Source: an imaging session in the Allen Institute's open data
# The cells that fire when a repeated picture pauses

A mouse watched the same drifting stripes appear every 0.7 seconds for 27 minutes. Now and then they failed to arrive on time, and about a fifth of the neurons recorded in its visual cortex became steadily more active while the screen stayed grey. The response was about twice as large as when long pauses were common. It looks like a cortex noticing a broken promise.

The same cells suggest a plainer story. Their activity begins to climb before the stripes are due. As a group they also rise when the stripes arrive on time but stand still, and when a continuously moving pattern slows down or turns. They behave like ordinary visual neurons that this particular moving pattern holds down. What this does not fully explain is why monotony makes their release so much stronger.

## The circuit and the experiment

Primary visual cortex (V1) receives the eye's signals through the thalamus and passes them to higher areas, including its neighbour, the lateromedial area (LM). In both, excitatory neurons tuned to the orientation and motion of edges are mixed with inhibitory neurons that set how strongly they respond. Predictive theories propose that such circuits also learn what should happen next and signal departures from it.

This session, from the Allen Institute's OpenScope programme, tested that idea for timing. A four-month-old male mouse carried a calcium indicator, jGCaMP8s, in the cell bodies of both excitatory and inhibitory neurons, which cannot be told apart here. A two-photon microscope followed 1,221 neurons in V1 and 979 in LM for 73 minutes, about 9.5 times a second. Each area was sampled at four nominal depths, near 55, 190, 310 and 400 µm. Activity is given as percent change in fluorescence (ΔF/F), an indirect measure of firing. The mouse had no task and could walk on a disc.

The stripes, called gratings, lasted 0.37 s and were normally separated by 0.33 s of grey. They came in three settings:

- **Monotonous.** One grating was shown 2,239 times. Occasionally it came early, came late or was left out, which produced 68 long gaps of about a second or more.
- **Mixed.** The rhythm was the same, but gratings drifted in 14 directions, and a few were motionless or missing. This block ran for six minutes before the monotonous one and again after it.
- **Irregular.** The single grating returned with unpredictable gaps, a third of them a second or longer.

Other blocks included back-to-back gratings, a continuous grating of varying speed, a movie and small patches for mapping. Both areas behaved like normal visual cortex: 86% of neurons distinguished the grating directions and 58% responded to a particular part of the screen. Responses to a grating reached half height after 54–75 ms in V1 and 76–89 ms in LM.

## A long gap drives two groups in opposite directions

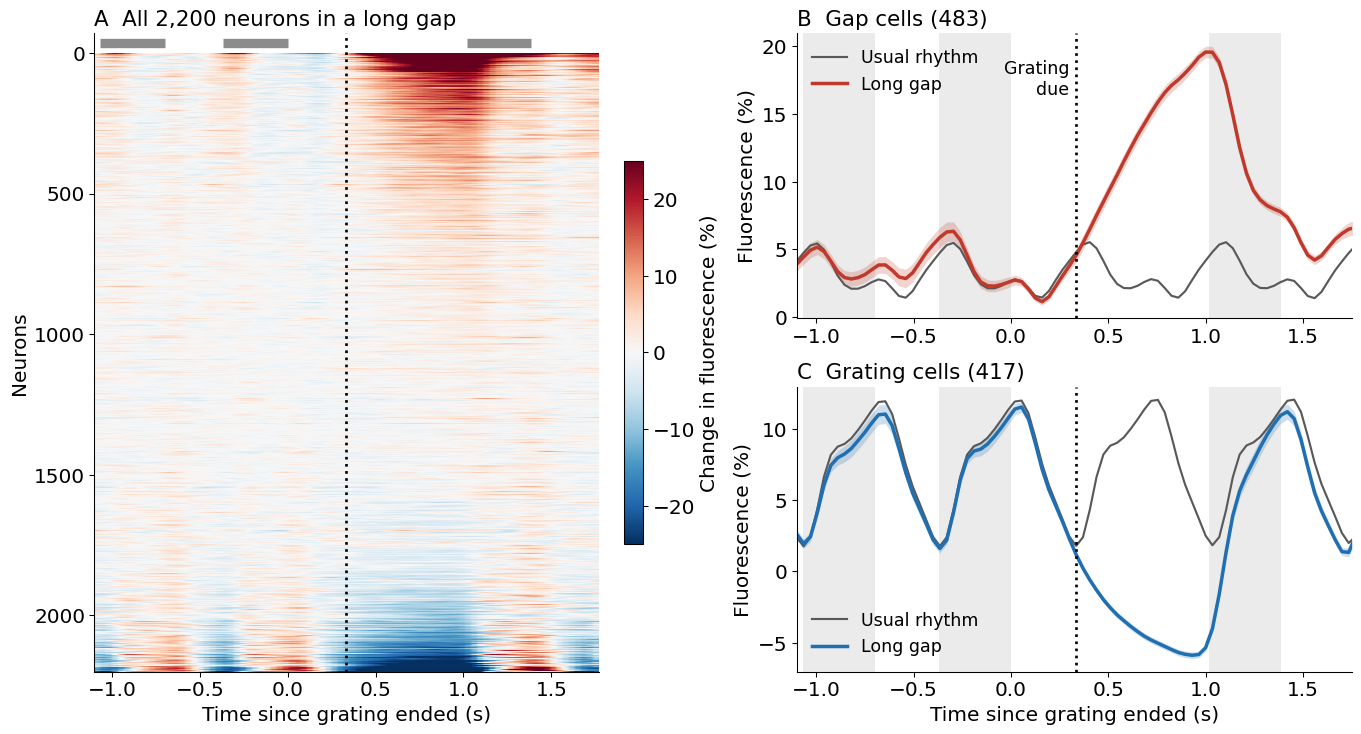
*Activity around a long gap in the monotonous block. Grey marks the gratings, and the dotted line the due time. In A, neurons are ordered on half of the gaps and shown for the rest.*

By the end of a long gap, 483 neurons (22%) were reliably more active than during the preceding cycle. I call them gap cells. Another 417 (19%), the grating cells, lost their usual drive and sank. No neuron passed the same test at randomly chosen moments of the ordinary rhythm. The typical gap cell rose by 10% ΔF/F, and 46 rose by more than 30%. The two groups nearly cancelled, so the average of all neurons rose by only about 1%.

The climb began roughly 0.2 s after the previous grating ended, in ordinary cycles as well as long ones. Normally the next grating cut it short. When none came, it continued through the due time with no visible step, and three quarters of gap cells peaked only in the last 0.15 s of the second. The returning grating halved their signal within 0.2 s. Grating cells showed no echo of the missing stimulus, and only five of all 2,200 neurons made a temporary bump near the time its response should have come.

Single gap cells were unreliable. The typical one exceeded its normal range in about a quarter of the gaps, and only about a tenth did so in more than half. They also climbed at different rates, most reaching half height between 0.38 and 0.72 s. The population as a whole nevertheless kept good time. Its pattern on a single gap revealed how long ago the grating had ended, with a median error of 56 ms against about 260 ms by chance. A readout fitted to the irregular block was equally accurate there, so this record of elapsed time needs no rhythm.

The climb belongs to the cells themselves. The surrounding tissue brightened only about a sixth as much, and rising and falling cells lay intermingled. Gaps produced no reliable change in walking, and the pupil widened by only about 1%.

Other work has found similar ramps. Inhibitory neurons that express the peptide VIP ramp up when familiar images are omitted (Garrett and colleagues, eLife, 2020). Spiking in visual cortex ramps through an omission without a break at the expected time (Nitzan and Buzsáki, Science Advances, 2025). VIP cells are far too rare to make up 22% of neurons, so many of the gap cells here are probably excitatory. The likely mechanism is that each grating suppresses them, and they recover at different rates once it ends.

## Gap cells prefer slower motion and other directions

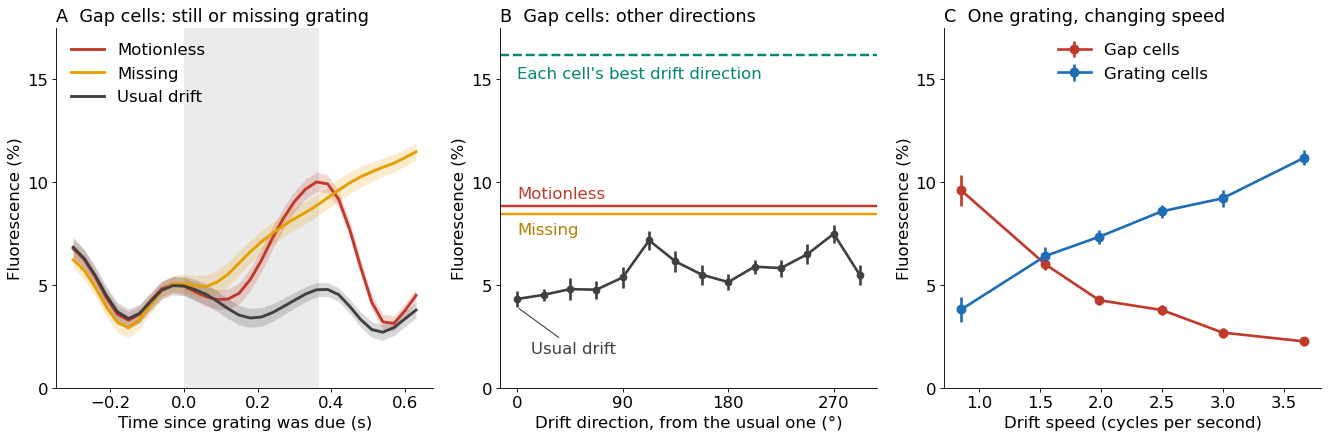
*A, B: gap cells in the mixed blocks, with best directions chosen on separate trials. C: a continuous grating of varying speed. These trials were not used to pick the cells.*

A neuron that reports a missing stimulus should be quieted when a full-contrast grating arrives on time. As a group, gap cells were not quieted if that grating stood still. In the mixed blocks they averaged 4.4% ΔF/F during the usual drifting grating, 8.2% when it was omitted, and 8.7% when it appeared motionless. Individually, 28% were reliably more active for the motionless grating than for the drifting one, and 2% showed the reverse. A tenth of gap cells supplied two thirds of the difference.

In a separate block, a grating of the usual orientation filled the screen while its speed wandered, unrelated to the mouse's own walking. As drift increased from about 0.9 to 3.7 cycles per second, gap cells fell from about 10% to 2% ΔF/F. Grating cells did the opposite, rising from about 4% to 11%. After allowing for walking, pupil size and time, 52% of gap cells were reliably less active at higher speeds and 9% were more active. The bigger a neuron's response to gaps, the more it tended to favour slow motion (rank correlation 0.41 across all neurons).

Motion as such does not silence them, however. Some 85% distinguished grating directions, and the usual direction, against which they were picked, was the group's worst. At its own best direction the average gap cell reached 16% ΔF/F, nearly twice its level for a motionless grating, and 44% were reliably more active for some drifting grating than for a grey screen. Briefly turning the continuous grating through a right angle raised the group about as much as halting it, to roughly 12% (eight trials each).

When gratings ran back to back, a quarter-second motionless one raised gap cells to 9.5% ΔF/F, while an equally brief blank left them at 4.4%. A still pattern actively drives at least some of them.

V1 neurons that respond when visual flow suddenly halts are known to favour slow speeds (Muzzu and Saleem, Cell Reports, 2021). This session links that preference to a different apparent error signal, the response to a pause in a rhythm. My guess is that neurons driven by the repeated grating recruit local inhibition onto neighbours that prefer other speeds or directions. A grey screen would lift that brake, and a better-suited pattern would add drive.

## Monotony roughly doubles the climb

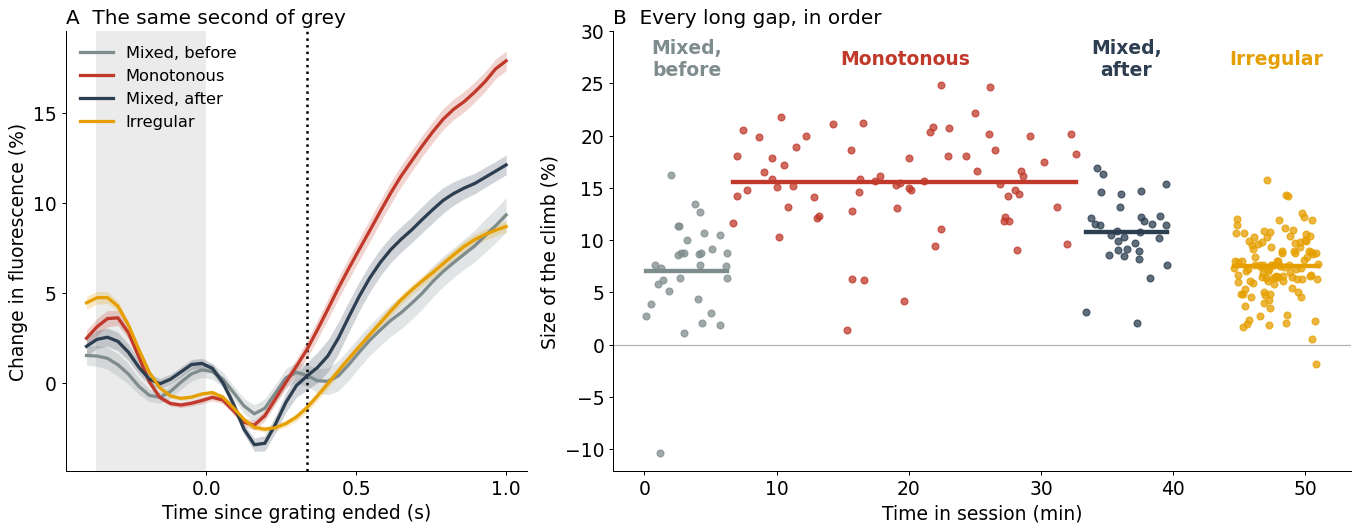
*The response to a long gap in four blocks. Each dot in B is one gap, and the lines are block means. The roughly 330 cells used here were picked with equal weight on all four blocks and measured on other gaps.*

The same second of grey had very different effects depending on what had come before. The climb measured 7.1% ΔF/F in the first mixed block, 15.6% in the monotonous block, 10.7% in the second mixed block and 7.5% in the irregular block. The monotonous block exceeded the irregular one in all eight imaging planes and in about four fifths of the cells. The climb also started sooner. By the due time the cells had risen about 4% ΔF/F from their lowest point in the monotonous block, against 1% in the irregular one.

Behaviour is an obvious suspect, because the mouse walked for 15% of the monotonous block and 69% of the irregular block, and walking reduced the climb somewhat. But with the disc nearly still, the climb was 17.2% against 7.8%. At similar pupil sizes it was 16.5% against 7.5%. When the preceding gap had been the usual length, it was 15.9% against 8.8%. Steady recording drift cannot explain a rise followed by a fall.

The enhancement came quickly. The first three long gaps, at 22, 38 and 41 s into the monotonous block, gave 12%, 14% and 18%. There was no further trend over the remaining 26 minutes. Neither rhythm nor a dense stream of gratings was enough, since the mixed blocks had both. The largest climb came when the same grating was repeated densely. The second mixed block did stay above the first, which could be a lasting trace or could reflect the mouse's greater arousal by then.

Two explanations survive. The circuit may form an expectation of one particular stimulus within a minute, and react more when a well-established expectation fails. Alternatively, hammering one set of inputs may build up suppression and adaptation, so that the circuit rebounds harder when the input stops. The irregular block cannot separate these, because it was both less predictable and sparser: gratings filled 31% of its time, against about half of the monotonous block.

I lean towards rebound. Huang and colleagues (Science Advances, 2026) compared fixed and jittered rhythms of the same average rate and found no difference in responses to deviant intervals, though with slower rhythms and in other visual and parietal areas. Gratings made familiar over days recruit inhibitory neurons that express somatostatin (Hayden and colleagues, Journal of Neuroscience, 2021), which makes those cells an untested candidate for the brake.

## A delayed burst follows the end of the grating

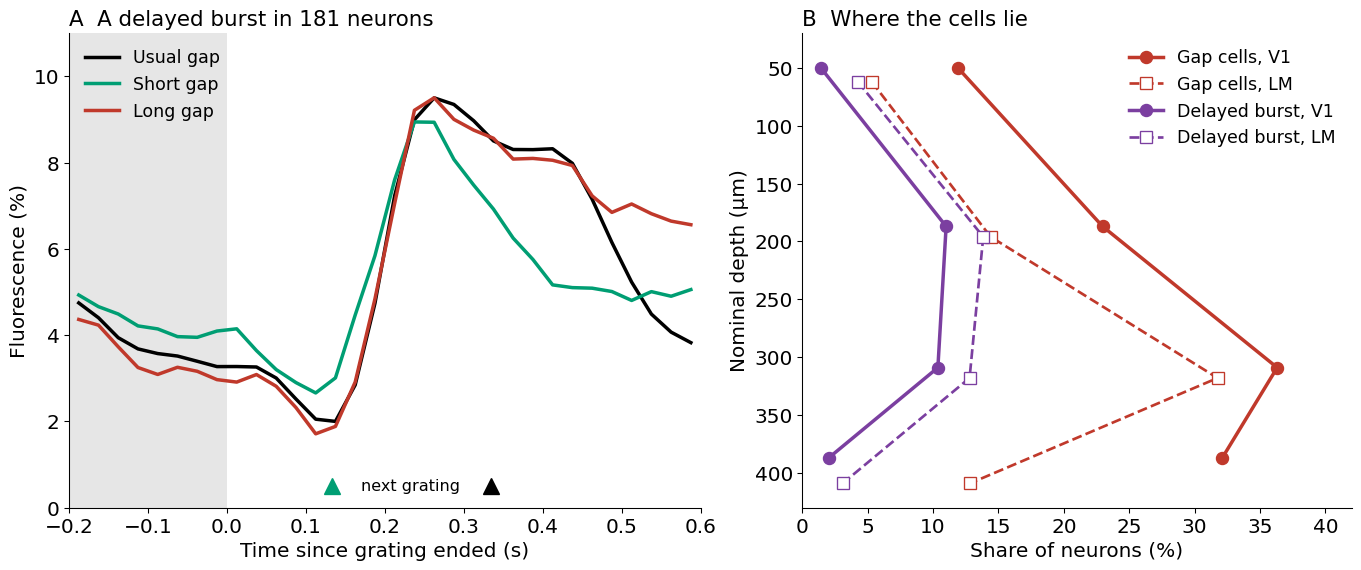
*A: neurons that fire shortly after a grating ends. Triangles mark the start of the next grating for short and usual gaps. B: the share of neurons in each group at each depth.*

Outside the gap cells, 181 neurons (8%) did something much faster. After a grating ended they dipped for just over 0.1 s, then jumped by about 7.5% ΔF/F. They reached half height at 0.20 s and peaked at 0.26 s. Over a quarter of gap cells also rose at that moment, so the two behaviours overlap. In the ordinary rhythm this burst falls just before the next grating, where it could easily be mistaken for anticipation.

It is timed from the previous grating. Half height came at 0.20 s in long gaps, at 0.18 s in the irregular block and at 0.23 s in the first minutes of the session. When the next grating came early, after only 0.13 s, the burst still reached half height at 0.19 s, about when that grating's signal was reaching the cortex, and then faded sooner than usual. It was not a response to that grating, because these cells showed no such jump when a grating began after a long gap.

Its size was more flexible than its timing. It was about half as large during walking as at rest, and similarly reduced in the irregular block. Delayed reactivation of mouse V1 after a flashed grating has been described before, though it lasted much longer (Funayama and colleagues, PLoS Biology, 2015). A dip followed by a sharply timed burst suggests rebound from brief inhibition, perhaps inherited from the thalamus.

## The middle depths carry most of the signal

Gap cells made up 9% of neurons in the top planes, 19% near 190 µm, 35% near 310 µm and 23% near 400 µm. Both areas peaked near 310 µm. The delayed burst was more confined, appearing in 11–12% of neurons at the two middle depths and 3% above and below. V1 leaned towards gap cells, with 27% against 16% in LM, while LM had more grating cells, 23% against 16%. With one site per area, that contrast is tentative.

The top planes were quiet. Only 19% of their neurons followed the repeated grating with a highly reproducible time course, compared with 91% near 310 µm, although 59% distinguished directions. The median neuron produced 1.4 large calcium events per minute at the top, about 4.5 at the middle depths and 1.1 in the deepest planes. Overall, a typical event reached 67% ΔF/F and fell by half in 0.1–0.2 s, and the busiest tenth of neurons supplied a third of the events.

Weak signals probably hide some activity, especially in the deepest planes. The shortage of gap cells at the top, however, remained among neurons with similar noise. The top planes were full of cell bodies, which the outermost layer of cortex is not, so the true depths are probably greater than the nominal ones. The middle planes may lie around layer 4, the main target of the thalamus, and layer 5, a major output layer. If so, gap cells are commonest in layer 5.

## Grating responses adapt quickly and barely register timing

Grating cells treated a mistimed grating much like any other. They reached 11.4% ΔF/F after the usual gap, 11.2% after a slightly longer one and 10.7% after a full second. An early grating gave 13.8%, but it rode on calcium left from the previous response, and early gratings also gave slightly more in the irregular block. Hardly any neuron was reliably more active across the 34 early gratings. After long gaps, 335 neurons were more active than usual, but most were gap cells still coming down.

Repetition itself did matter. A separate block identified 303 neurons driven by the repeated grating. Their response, measured above their level on a grey screen, was 18% ΔF/F in the first mixed block and 14% during monotony. The mouse's movement strengthened these responses by about half, but the drop remained among moving trials. It was complete by the second minute, and two thousand further repeats did not deepen it. The response even rose late in the block, as the pupil widened. Once the directions were mixed again it stood at 21%.

This looks like short-term adaptation, such as depression of heavily used synapses, with no lasting loss. Its exact pace is uncertain, because the mouse also slowed down during that first minute.

## A change of scene stirs every depth

When mixed directions returned after 27 minutes of monotony, average ΔF/F over the first five seconds was 1.9 times that of the preceding half minute. It exceeded every five-second stretch of the monotonous block. The largest gain, 7% ΔF/F, came near 310 µm. Even the quiet top planes gained 5%, reaching 3.5 times their low starting level. The mouse also started walking at that moment. But the start of the movie produced a similar surge, 2.2-fold overall and 3.2-fold at the top, with no change in walking speed. The switches into monotony and into the small mapping patches produced none.

Each of these changes happened only once. They suggest that rich new content recruits even the upper neurons, which largely ignored altered timing, probably because new patterns reach inputs that have not adapted, helped by a jolt of arousal.

## What this session adds

In this one passive mouse, the response to a missing stimulus was large, widespread and sensitive to context, yet almost nothing in it marked the moment the stimulus was due. The circuit kept time from the last event, with a burst at a quarter of a second and a spread of slower climbs after it. Many of the climbing neurons prefer slower motion or other directions than the repeated grating offered. Whether their doubled response under monotony deserves to be called an expectation remains open. An irregular sequence just as dense as the regular one, shown to these same cells, would help decide.

